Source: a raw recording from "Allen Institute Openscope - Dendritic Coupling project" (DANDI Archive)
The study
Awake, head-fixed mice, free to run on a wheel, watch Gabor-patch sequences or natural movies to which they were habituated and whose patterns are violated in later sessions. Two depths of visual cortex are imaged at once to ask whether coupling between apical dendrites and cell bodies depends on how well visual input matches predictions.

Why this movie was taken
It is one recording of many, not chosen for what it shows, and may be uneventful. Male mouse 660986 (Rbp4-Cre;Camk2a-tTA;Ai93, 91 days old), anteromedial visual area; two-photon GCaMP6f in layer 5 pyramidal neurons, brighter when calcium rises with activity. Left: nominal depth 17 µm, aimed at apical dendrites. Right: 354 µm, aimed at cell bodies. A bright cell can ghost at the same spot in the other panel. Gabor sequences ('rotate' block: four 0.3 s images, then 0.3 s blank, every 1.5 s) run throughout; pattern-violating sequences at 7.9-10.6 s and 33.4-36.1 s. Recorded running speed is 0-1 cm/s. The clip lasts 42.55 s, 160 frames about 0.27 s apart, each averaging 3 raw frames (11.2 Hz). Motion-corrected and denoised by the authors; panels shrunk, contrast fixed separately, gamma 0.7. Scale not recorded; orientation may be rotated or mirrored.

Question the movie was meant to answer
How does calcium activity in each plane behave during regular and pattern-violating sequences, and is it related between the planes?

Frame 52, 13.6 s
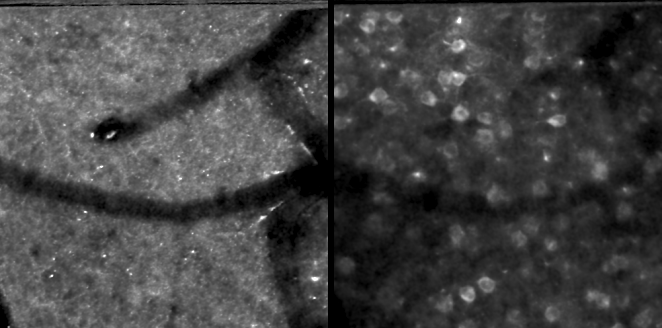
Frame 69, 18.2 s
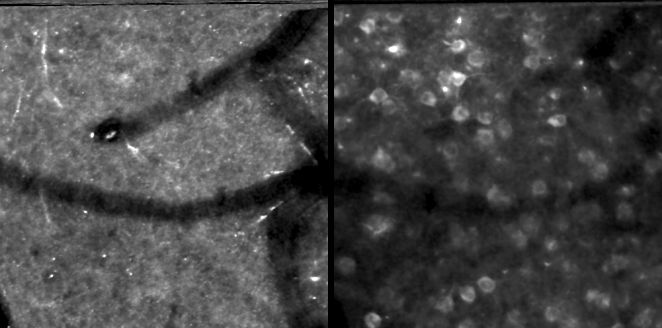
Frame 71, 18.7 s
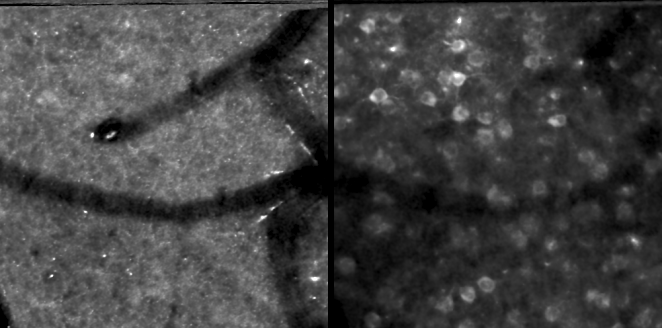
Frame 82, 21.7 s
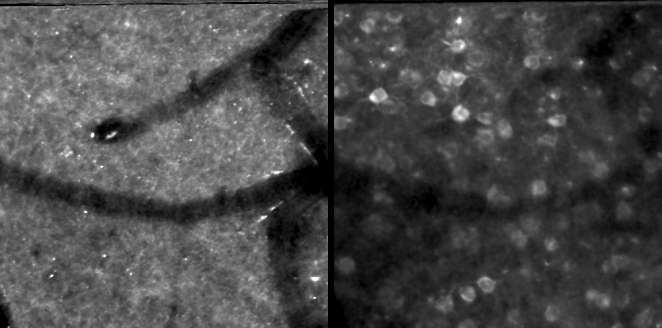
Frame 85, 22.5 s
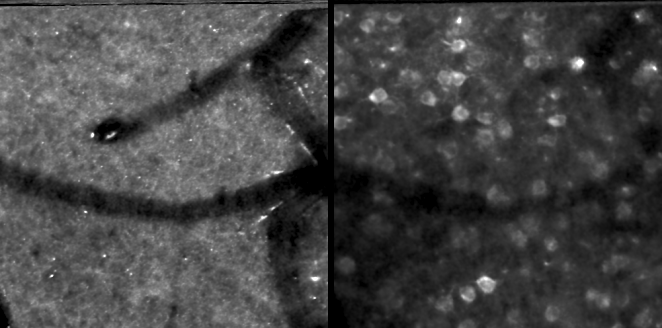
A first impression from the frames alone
Widely separated tuft branches load and clear together as one short event. Seen: long thin branches, a segment near the lower vessel and a separate comma-like segment by the upper vessel's tip appear by 17.9 s, peak at 18.2 s and have nearly gone by 18.7 s. Two compact deep spots peak in the same frame. Established: dendritic calcium spikes or back-propagating bursts can fill much of a tuft. Inference: this may be one neuron's tuft, with gaps where branches leave the plane, or several tufts recruited together. The second case would be rarer and more informative about layer 1 input. It occurs in regular sequences.

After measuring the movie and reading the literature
Separate upper branches briefly lit together, likely one neuron
In one event lasting under a second, several separate branch pieces near the brain surface brightened and dimmed together, probably because they belong to one neuron, which is well-known behaviour, but the clip cannot prove that they do.

The test that would decide this could not be run. To show that the pieces lit at 18.2 s are one apical tuft, they must fire together again. They fire once in this clip and were found in 0 of 2 same-mouse movies.

The event itself is real. Six segments and a fainter beaded continuation of the 'comma' brighten at frame 68, peak at 69 and are nearly gone by 71. Main branches reach 18-33 robust standard deviations. In 4 of 4 large segments, a mask drawn on frame 70 alone makes frame 68 the brightest outside the event. Motion and background do not change. The deep plane lacks the line pattern, apart from an overlap at F's lower end.

A layer 5 tuft crossing a thin section appears as disconnected pieces, so one neuron is the natural reading. The four largest pieces agree within 0.09 frame, tighter than any of 19 multi-segment events on day 79. There, one set of six segments fired together twice with a single brilliant deep cell.

Other measurements weaken it. Across that day-79 clip, in a running mouse, partners rejoined in only 181 of 663 comparisons, above chance (0.27 against 0.06) but often not, so such events frequently mix neurons. Repeat tests elsewhere gave 0 of 3 and 0 of 6. In the present event a junction-side group also brightens, partly a frame earlier, and the whole panel is slightly raised. Five to seven deep cells peak at frames 68-70. Other neurons were therefore active. I give one tuft 0.65 and several tufts 0.31.

The pictures are denoised, averaged over three raw frames and shrunk. That cannot draw long branches, but it merges anything closer than about 0.27 s and could make separate cells look simultaneous. A 42-s excerpt hides repeats elsewhere in the session. Contrast is fixed, so display scaling does not create the time course.

Unknown here: the parent cell, and whether a tuft calcium spike or a somatic burst caused the signal. The link to a slight movement is post hoc on three bins.

Joint activity of sibling branches is established: r=0.92, with 3% branch-specific transients, in visual cortex (PMC6974354). Barrel cortex work admits the same one-or-two-neuron ambiguity (PMC7001879). Only the area is new. No paper for this dandiset was found. Session-long, full-rate traces of A, B, D and F would settle it.

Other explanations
1. Two or more tufts recruited together: 0.31. For: the junction-side group partly peaking a frame earlier, raised whole-panel brightness, deep cells peaking at 68-70; mixed events are common in the day-79 running clip; D is isolated from A/B/F. The clip's only non-zero running bin (frames 65-72, 1 cm/s) has the most deep peaks; with two day-92 bins a permutation gives p=0.0005, but the test was chosen after looking, on 3 bins. Against: the four main segments agree within 0.09 frame, while deep cells peak at 68, 69 or 70.

2. Crosstalk from deep cells: <0.02 for the whole pattern. No A, B, C, D or G lines in the deep plane (z <=3.8 at frame 69). F overlaps deep spot (45,228) (z 14), but F decays faster (0.44 against 0.83 at frame 70). Ghosts at (62,49) and (125,77) are separate.

3. Motion or focus change: <0.02. Shift and background correlation are unchanged.

4. Denoising or averaging making the pattern: about 0.01. Neither would draw long branches, but see the full report for what they can blur.

5. Passing axons: about 0.01 (inference from thickness).

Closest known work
Nearest: PMC6974354 (opened by passages). V1 layer 5 tufts in awake mice: sibling branches correlate at r=0.92 with GCaMP6f; 3% of transients are branch-specific; about 40% of somatic events fade before the distal tuft; coupling is unaffected by locomotion or visual stimulation. Same: near-simultaneous calcium in several tuft branches. Differs: sparse labelling with traced neurons, V1, fast imaging; here dense labelling, area AM, untraced. Left as new: only the area, with no added mechanism.

PMC7001879 (opened by passages): barrel cortex layer 5 tufts (Rbp4 mice), events >100 um, segmented by covariance; says a putative tree may be two synchronised neurons, the same ambiguity as here.

PMC10192216 (opened by passages): sister dataset; discontinuous segments grouped as one ROI, but planes likely include independently active segments of the same neurons.

PMC10860604 (opened by passages): sister study of pattern-violation responses in dendrites and somata.

PMC13277889 and PMC13612898 (abstract openings only): tuft spikes with glutamate imaging in premotor cortex; not read.

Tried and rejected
- Repeat of the same tree on days 92 and 79: not found. F's mask reached z=18.5 at day-92 frame 1, but by eye it belongs to differently arranged branches.
- Repeat within the clip: best spatial match to frame 69 more than 5 frames away is r=0.15.
- Repeat co-activation over all multi-segment events: informative only on day 79, and mixed (181 of 663).
- Second events in C and D: crosstalk and isolated pixels.
- Parent cell by time course: three deep candidates peak in frame 69, none decisive.
- Segment correlations outside the event: mostly slow baseline change, uninformative.
- My first shifted-mask test was partly circular; masks from frame 70 replaced it for frame 68.

